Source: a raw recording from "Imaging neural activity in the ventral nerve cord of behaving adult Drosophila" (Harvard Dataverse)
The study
The authors open the dorsal thorax of adult flies to image nerve cord neurons by two-photon microscopy during limbed behaviour. Moonwalker Ascending Neurons (MANs) run from the nerve cord to the brain; earlier artificial activation work linked them to backward walking, but their natural activity was unknown.

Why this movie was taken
It is one whole trial of many, collected to relate MAN activity to spontaneous behaviour; it was not chosen for its content. A tethered female stands on an air-supported ball. Left: x-z cross-section of the neck connective; GCaMP6s (cyan) reports calcium, tdTomato (red) is activity-independent, white is both. The line labels a dorsal and a ventral pair, but spots are not individually identified and the fly's left and right are unrecorded. 0.104 µm/px horizontally; depth scale unknown. Shared shifts or brightness changes suggest tissue motion. Right: infrared side view, with a computed yellow tint on pixels that moved; black where video is missing (it covers 0.8-245.4 s). 300 frames, 0.821 s apart, each a mean of 2 scans, smoothed, no motion correction added; steps and walking direction are not resolved. No air puff was recorded.

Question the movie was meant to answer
Does calcium in the labelled axons change over the trial, and is any change related to the fly's movements?

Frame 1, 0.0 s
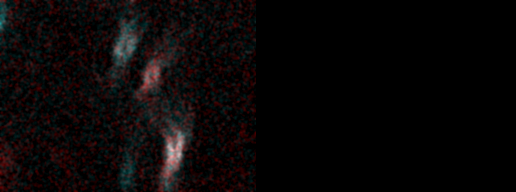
Moonwalker Ascending Neurons carry signals from the leg-controlling ventral nerve cord up to the brain, and here their axons are cut in cross-section as they pass through the neck connective of a living, tethered fly standing on a floating ball. Each axon should appear as a compact spot, stretched in depth because two-photon optics resolve depth poorly. When an axon fires, calcium enters through voltage-gated channels and GCaMP6s brightens, rising over a fraction of a second and decaying over a second or more, while tdTomato reports only how much labelled axon lies in the plane. A real calcium rise should therefore lift GCaMP6s relative to tdTomato; tissue motion should shift or dim both. Earlier forced activation linked these cells to backward walking; this trial asks when they are active on their own.

At the start, three main labelled profiles are visible. The deepest-lying or shallowest cannot be assigned to the dorsal or ventral pair. One carries both proteins strongly, one is relatively richer in GCaMP6s, and the one between them is richer in tdTomato, with fainter GCaMP6s-rich profiles nearby and at the edge. These ratios probably mix expression with resting calcium, so one frame cannot establish activity. The fly's behaviour is not yet recorded.

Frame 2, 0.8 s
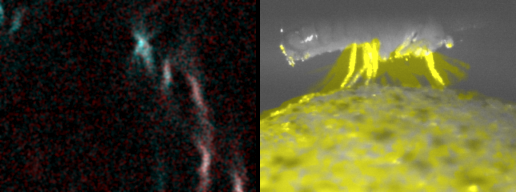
The fly is moving its legs vigorously, and the ball is probably turning under them: movement is detected in a wide fan beneath the body, around several legs, and across the ball's surface. Because video only begins here, this does not mark the start of the bout, and the walking direction is unresolved.

The neck connective is being displaced at the same time. The upper axon profile and the faint one at the edge shift the same way by roughly 1.5 µm, and the deep axon appears twice, about 3.5 µm apart, with a bent streak above it that is probably a second copy of the middle axon. Each frame averages two scans, so these are probably the same axons caught in two positions while leg and body movements tug on the connective, not additional axons.

The upper profile now has a brighter GCaMP6s core, and the one beside it looks less tdTomato-dominated, which would fit calcium entry during movement. With the sampled tissue so changed, however, a different section through the axons, or mistaken matching between them, could explain this too.

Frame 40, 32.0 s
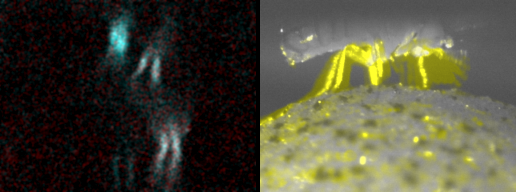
Calcium in the upper two Moonwalker axon profiles stays high for several seconds after walking ends, while the deep profile loses it. From about 3.3 to 10.7 s the middle and hind legs are mostly planted and the forelegs reach down in front toward the ball, which jitters slightly; GCaMP6s stays rich in both upper profiles, then fades as the forelegs lift to the head at 12-15 s, probably grooming. The earlier foreleg action may have been pushing at the ball. In other flies, MANs were more prominently active in pushing and backward walking than in forward walking (PMC10076225).

Renewed walking at 15.6 s does not raise the upper profiles at once. As the ball slows at 19.7-21.3 s, all three profiles gain GCaMP6s while the connective jumps by 2-3 µm. The ratio stays high after the axons settle back into single profiles and then declines while the fly stands, so this is probably spiking around the stop followed by clearance, not displacement. When walking resumes at about 25 s calcium rises again, in the upper profiles by 27.1 s and in the deep one most at 31.2 s, exceeding the earlier rise.

The paired profiles now are probably single axons caught in two positions, because each frame averages two scans of a moving neck. Whether these rises accompany backward walking cannot be determined.

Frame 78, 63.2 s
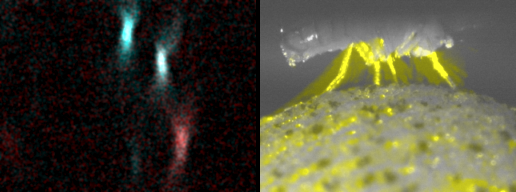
Two Moonwalker axons, the neighbouring upper profiles, lose and regain calcium together, while the deep axon follows a different course. Both upper axons are rich in GCaMP6s until about 37 s and decline over the next 6 s although the fly is mostly still walking. They stay low while it stands from 44 to 49 s and through the first five seconds of the next walking bout, which starts at 50.1 s. They then jump at 55.8 s and remain high now. The jump coincides with a displacement of the connective by about 2 µm but long outlasts it, so it is probably calcium.

The deep axon loses GCaMP6s while the fly stands, then gains more than threefold relative to tdTomato within about 1.5 s of walking onset, when the upper pair is still quiet; the thin profile beside it brightens over the next few seconds. Tissue motion alone cannot easily explain such different courses. The upper two are probably one left-right pair sharing input, with the deep axon in the other pair.

The deep axon therefore seems tied more closely to walking itself, whereas the upper pair joins partway through a bout. It may report a particular action, such as backward walking, pushing or turning, but these frames cannot show which.

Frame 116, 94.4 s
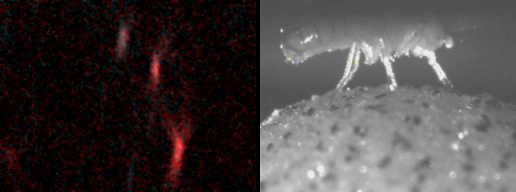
The upper Moonwalker axons go through another shared calcium cycle, supporting their grouping as a pair with common input, and again join a walking bout late. Their GCaMP6s drains away after the fly stops at about 66 s, stays low when walking resumes at 73.1 s, and rises only from 76.4 s, reaching strong levels at 78.8-84.6 s. It is already declining by 87 s while the ball still turns, and tdTomato dominates both axons now that the fly is still. Persisting tdTomato argues against simple loss of the axons from the plane. Standing thus usually goes with falling calcium, as earlier signal clears over a few seconds, but walking alone is not sufficient; the trigger may be a particular phase or direction of walking.

The deep axon responds sooner. Its GCaMP6s more than doubles relative to tdTomato within about a second of walking onset, climbs to roughly five times its standing level at 81-86 s, and clears after the stop. The thin GCaMP6s-rich profile beside it also brightens during the bout and remains bright at 89.5 s, after the upper pair's peak. These could be the other pair, though the thin profile has too little tdTomato to rule out a contribution from neck motion.

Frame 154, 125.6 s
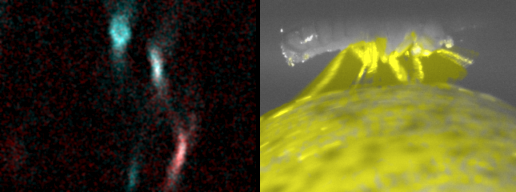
The upper Moonwalker pair passes through three shared calcium rises, none of them at the start of walking. Walking begins at 96.9 and 121.5 s, but GCaMP6s climbs only at 103.4 and 124.8 s, each time just after the ball has almost stopped turning for a moment. The third rise, at 111.7 s, comes as the ball slows to a halt, so the moderate signal while the fly stands at 114.9 s probably lingers from it; it is gone by 120.6 s. Fast walking is not the trigger: the ball is smeared by rapid rotation at 97.7, 100.2 and 109.2 s while the pair is low, as well as at 105.1 s and now, when it is high. Momentary slowing would fit a reversal, a turn or a push against the ball, but direction remains unresolved.

The deep axon behaves differently. It gains GCaMP6s within a second or two of each walking onset while the upper pair is quiet, and loses it while the fly stands; the thin profile beside it brightens more slowly. This supports a second, separately driven pair more closely tied to walking, although at 111.7 s all of them rise together.

The upper axon's round, ring-like outline now could reflect displacement between the averaged scans or a different section; swelling cannot be inferred.

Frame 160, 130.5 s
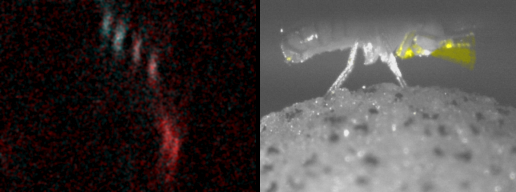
The upper Moonwalker pair loses calcium after walking stops, and foreleg sweeps at the head do not renew it. The ball slows sharply by 126.4 s and is still from about 127.2 s, while the middle and hind legs stay planted and the forelegs sweep in front of the head, probably grooming. GCaMP6s nevertheless remains clear in both upper axons through 128.9 s, fading only gradually relative to tdTomato. This supports reading earlier signal in a standing fly as lingering calcium, although a few spikes after the stop could also prolong it. As at 12-15 s, head-directed foreleg movement alone appears insufficient to activate this pair, unlike the lower foreleg action toward the ball at 3-11 s, which accompanied high calcium.

The deep axon gains GCaMP6s slightly around 126.4 s, then becomes tdTomato-dominated as its thin GCaMP6s-rich neighbour fades, consistent with a separate signal also ending.

The doubled profiles at 129.7 and 130.5 s are probably the same axons displaced between averaged scans, perhaps by head or foreleg movement. Splitting dims both proteins, so the shift toward tdTomato, rather than the dimming, indicates calcium decline.

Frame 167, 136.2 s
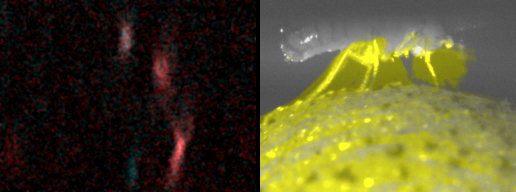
The upper Moonwalker pair stays quiet as the fly starts walking again, while the deep axon and the thin profile beside it gain calcium. The forelegs nearly stop at 133.0 s, held out in front while the other legs stay planted. By 134.6 s the legs are moving vigorously and the ball is turning. Through this change the upper pair's calcium keeps draining away: one axon fades from GCaMP6s-rich at 131.3 s to slightly tdTomato-dominated now, and its neighbour is already strongly so. Starting to walk is therefore not enough to drive them, as at 50.1, 73.1, 96.9 and 121.5 s.

The deep axon's GCaMP6s roughly doubles relative to tdTomato between 134.6 s and now, and the thin profile, barely visible while the fly stood, shows GCaMP6s faintly at 135.4 s and clearly now. This repeats the earlier pattern of a second set of axons recruited within a second or two of movement. However, the thin profile has little tdTomato to control for displacement, so tissue motion could contribute to its change.

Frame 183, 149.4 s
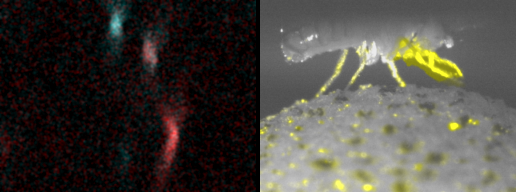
The upper Moonwalker pair joins in partway through this walking bout, then loses calcium once the fly stops to move its forelegs. Both axons are quiet until 137.9 s, when the ball briefly slows, then GCaMP6s-rich by 138.7 s and strong at 139.5-140.3 s. They dip after the fly halts for about a frame at 141.2 s and brighten again from 143.7 s as walking continues. The first rise comes about 4 s after walking began, so the trigger is probably a change within the bout, such as direction or leg force. Ball speed does not separate the states, since the pair is high both when markings are smeared and when they are distinct.

The deep axon, already raised by walking, gains more GCaMP6s at 140.3 and 143.7-145.3 s and loses it at the halt and after the final stop; its thin neighbour is brightest at 145.3 s. The two putative pairs can therefore be active together, not only separately.

By 146.9 s the ball is almost still and the forelegs sweep ahead of the head and down toward the ball, grooming or reaching. The axons fade unevenly: the uppermost keeps its GCaMP6s while its partner declines, perhaps because of stronger activity or slower clearance.

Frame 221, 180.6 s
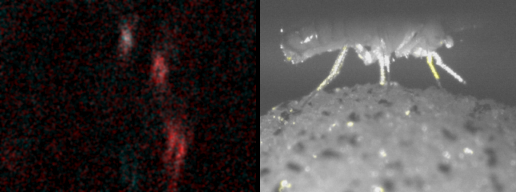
Prolonged walking need not raise calcium in the upper Moonwalker pair. Leftover signal drains away as the fly walks from 151 s, and both axons stay tdTomato-dominated through the rest of that bout, the pause at 160-163 s and the first five seconds of the next, including fast ball rotation at 165.0 s. GCaMP6s then returns abruptly in both, starting at 169.9 s just after the ball slows and peaking at 170.8 s. The signal lasts through a short halt and a further few seconds of walking, lingers at 175.6 s with the ball still and a foreleg sweeping, and has declined now that the fly stands.

The deep axon follows walking more closely. Its GCaMP6s rises about threefold relative to tdTomato by 152.7 s while the upper pair is falling, outlasts the stop by a few seconds, and climbs again from 165.8 s. Its thin neighbour is faint at 154.3 s and bright at 165.0 s, slightly ahead of the deep axon, so my grouping of these two as one pair is less secure. All four are elevated at 169.9-170.8 s, when the deep axon reaches its highest level so far, suggesting occasional shared drive; the upper profiles are doubled by neck motion at 169.9 s, but the ratio stays high after they merge.

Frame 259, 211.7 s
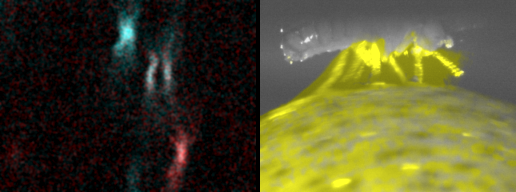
The upper Moonwalker pair goes through three more calcium rises, each beginning after walking is under way. Walking starts at about 183 s with the pair quiet. At 185.5 s both axons are just starting to gain GCaMP6s, and they peak at 187.2 s, shortly before the fly stops at 188.8 s. The signal at 191.2 s, with the ball still and forelegs sweeping, probably grooming, is therefore lingering calcium; it is low by 196.2 s. The pair rises again at 198.7 s, about 4 s after walking resumed, peaks at 200.3 s, falls to a moderate level by 206.8 s, and is strong from 208.5 s until now. The ball's markings are streaked now but distinct at 201.1 s, so calcium does not depend simply on ball speed. The uppermost axon's larger GCaMP6s share changes in proportion with its partner's, so it is mostly a fixed difference, probably of expression.

The deep axon gains GCaMP6s from 183 s, before the upper pair, and peaks with it at 187.2 s. It then stays largely tdTomato-dominated through the pair's next two peaks despite walking, rising only modestly by 210 s. Separate drive is again likely, but walking does not always recruit the deep axon strongly. Its thin neighbour brightens between 201 and 204 s without it, so their pairing stays doubtful. The partner's doubling now is probably neck motion between scans, not a new axon.

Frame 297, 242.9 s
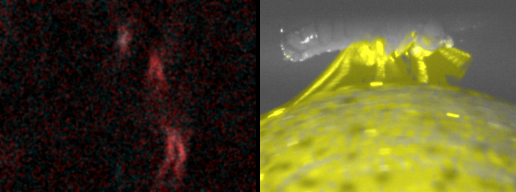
The deep Moonwalker axon takes over as the active one while the upper pair stays mostly quiet, the clearest sign so far that these axons have separate drive. The upper pair's calcium is already falling by 213 s during walking; after the fly stops at about 216 s only a modest remnant is left, and by 222.4 s tdTomato dominates all three main axons as walking restarts. The deep axon then rises slowly for a few seconds, more abruptly at 226.6 s, and peaks at 227.3 s. It falls by 229.9 s, climbs again to a stronger peak at 235.6 s while the fly walks, and is still high at 238.0 s just after the stop. That last signal is therefore probably lingering calcium, perhaps with some firing around the stop. By now it has cleared.

The upper pair brightens only briefly and weakly, at about 229.9 s, in this bout of more than 15 s, so sustained walking is clearly not sufficient for it. It is low now, less than a second into the next bout.

The thin neighbour does not match the deep axon reliably. It is bright at 216.7 s, when the deep axon is fading, dim at the deep peak of 227.3 s, but bright with it at 235.6 s. They may share some drive associated with walking without forming a simple pair.

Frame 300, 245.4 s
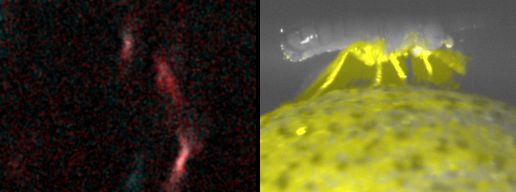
The upper Moonwalker pair stays quiet as walking continues to the end of the trial. tdTomato dominates both axons, at among the lowest GCaMP6s levels of the trial, while the legs keep moving and the ball keeps turning, its markings smeared to varying degrees. GCaMP6s rises within a fraction of a second of firing, so sensor delay is a poor explanation: the pair was probably not strongly driven in these seconds. But the bout is only about 3 s old, and in earlier bouts the pair joined 3-7 s after walking began. Its silence here is thus typical of early walking, and a later rise cannot be excluded.

The deep axon gains a little GCaMP6s relative to tdTomato by 245.4 s and its thin neighbour shows faint GCaMP6s from 243.8 s, hinting at weak activity early in the bout, as at earlier walking onsets. However, the deep axon's doubled profile has merged into one, brightening both proteins, so only the small ratio shift could be calcium. The merging supports neck motion as the cause of doubling.

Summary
Moonwalker axons carry signals from the leg-controlling nerve cord to the brain. Spiking admits calcium, which brightens GCaMP6s relative to tdTomato within a fraction of a second, then clears over a few seconds. In this trial calcium rose and fell repeatedly while the fly alternated between walking, standing and foreleg movements. The two upper axons changed almost in lockstep and probably share input. They were high at 3-11 s as the forelegs worked low in front of the ball, then at about 20-23, 27-38, 56-66, 77-86, 104, 112, 125, 139-147, 171-175, 187, 199-205 and 209-213 s. Most rises began 3-7 s into a walking bout, not at its start, and the calcium faded after the fly stopped. The deep axon usually gained calcium within a second or two of walking onset, while the upper pair was quiet, and lost it during standing. It sometimes peaked with the pair (21.3, 170.8, 187.2 s) and sometimes without it (227.3, 235.6 s). The upper pair was quiet at the end, about 3 s into a last bout.

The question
Largely answered for calcium, partly for movement. Calcium clearly changes: the upper pair's GCaMP6s-to-tdTomato ratio varies about sixfold and the deep axon's several-fold, while tdTomato stays roughly steady, and the axons follow different courses, so displacement cannot be the main cause. The deep axon and its thin neighbour follow walking moderately well, though not in every bout. The upper pair's relation is looser: standing goes with decline, but walking is not sufficient (50.1-55, 153-160, 164-169, 222-238 s) and ball speed does not predict it. Backward walking cannot be tested here, because direction is unresolved. In other flies, MANs were more prominently active in ball pushing and backward walking than in forward walking (PMC10076225), which could explain this selectivity.

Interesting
First, the deep axon follows walking onset while the upper pair waits (50.1-55 s), and can be active without it (227.3, 235.6 s). Dorsal and ventral Moonwalker neurons may carry different information: general walking versus a particular action. I am fairly confident of the separation, but not of the identities. Tracing each axon and imaging with ball-rotation measurements would test it.

Second, the upper pair's rises within walking bouts nearly all begin just after a moment when the ball turns slowly (for example 102.6, 124.0, 137.9, 169.1 s), and many coincide with sudden displacement of the neck connective. This would fit a pause, reversal or forceful push against the ball. Confidence is moderate for the timing, low for the cause: about half of the slow moments that began with low calcium led to no rise, and a similar comparison in two trials of another fly showed no link to displacement. Three-axis ball rotation and leg tracking, then silencing leg sensory neurons, could separate these.

Third, the upper pair stayed active at 3-11 s with little walking, while the forelegs reached toward a slightly jittering ball, yet faded during head-directed sweeps (12-15, 127-133 s). Pushing is a plausible drive, but lingering calcium may contribute. Comparing pushing, grooming and backward walking in the same flies would decide. The uppermost axon's larger GCaMP6s share stays nearly proportional to its partner's, so it is probably mostly expression.

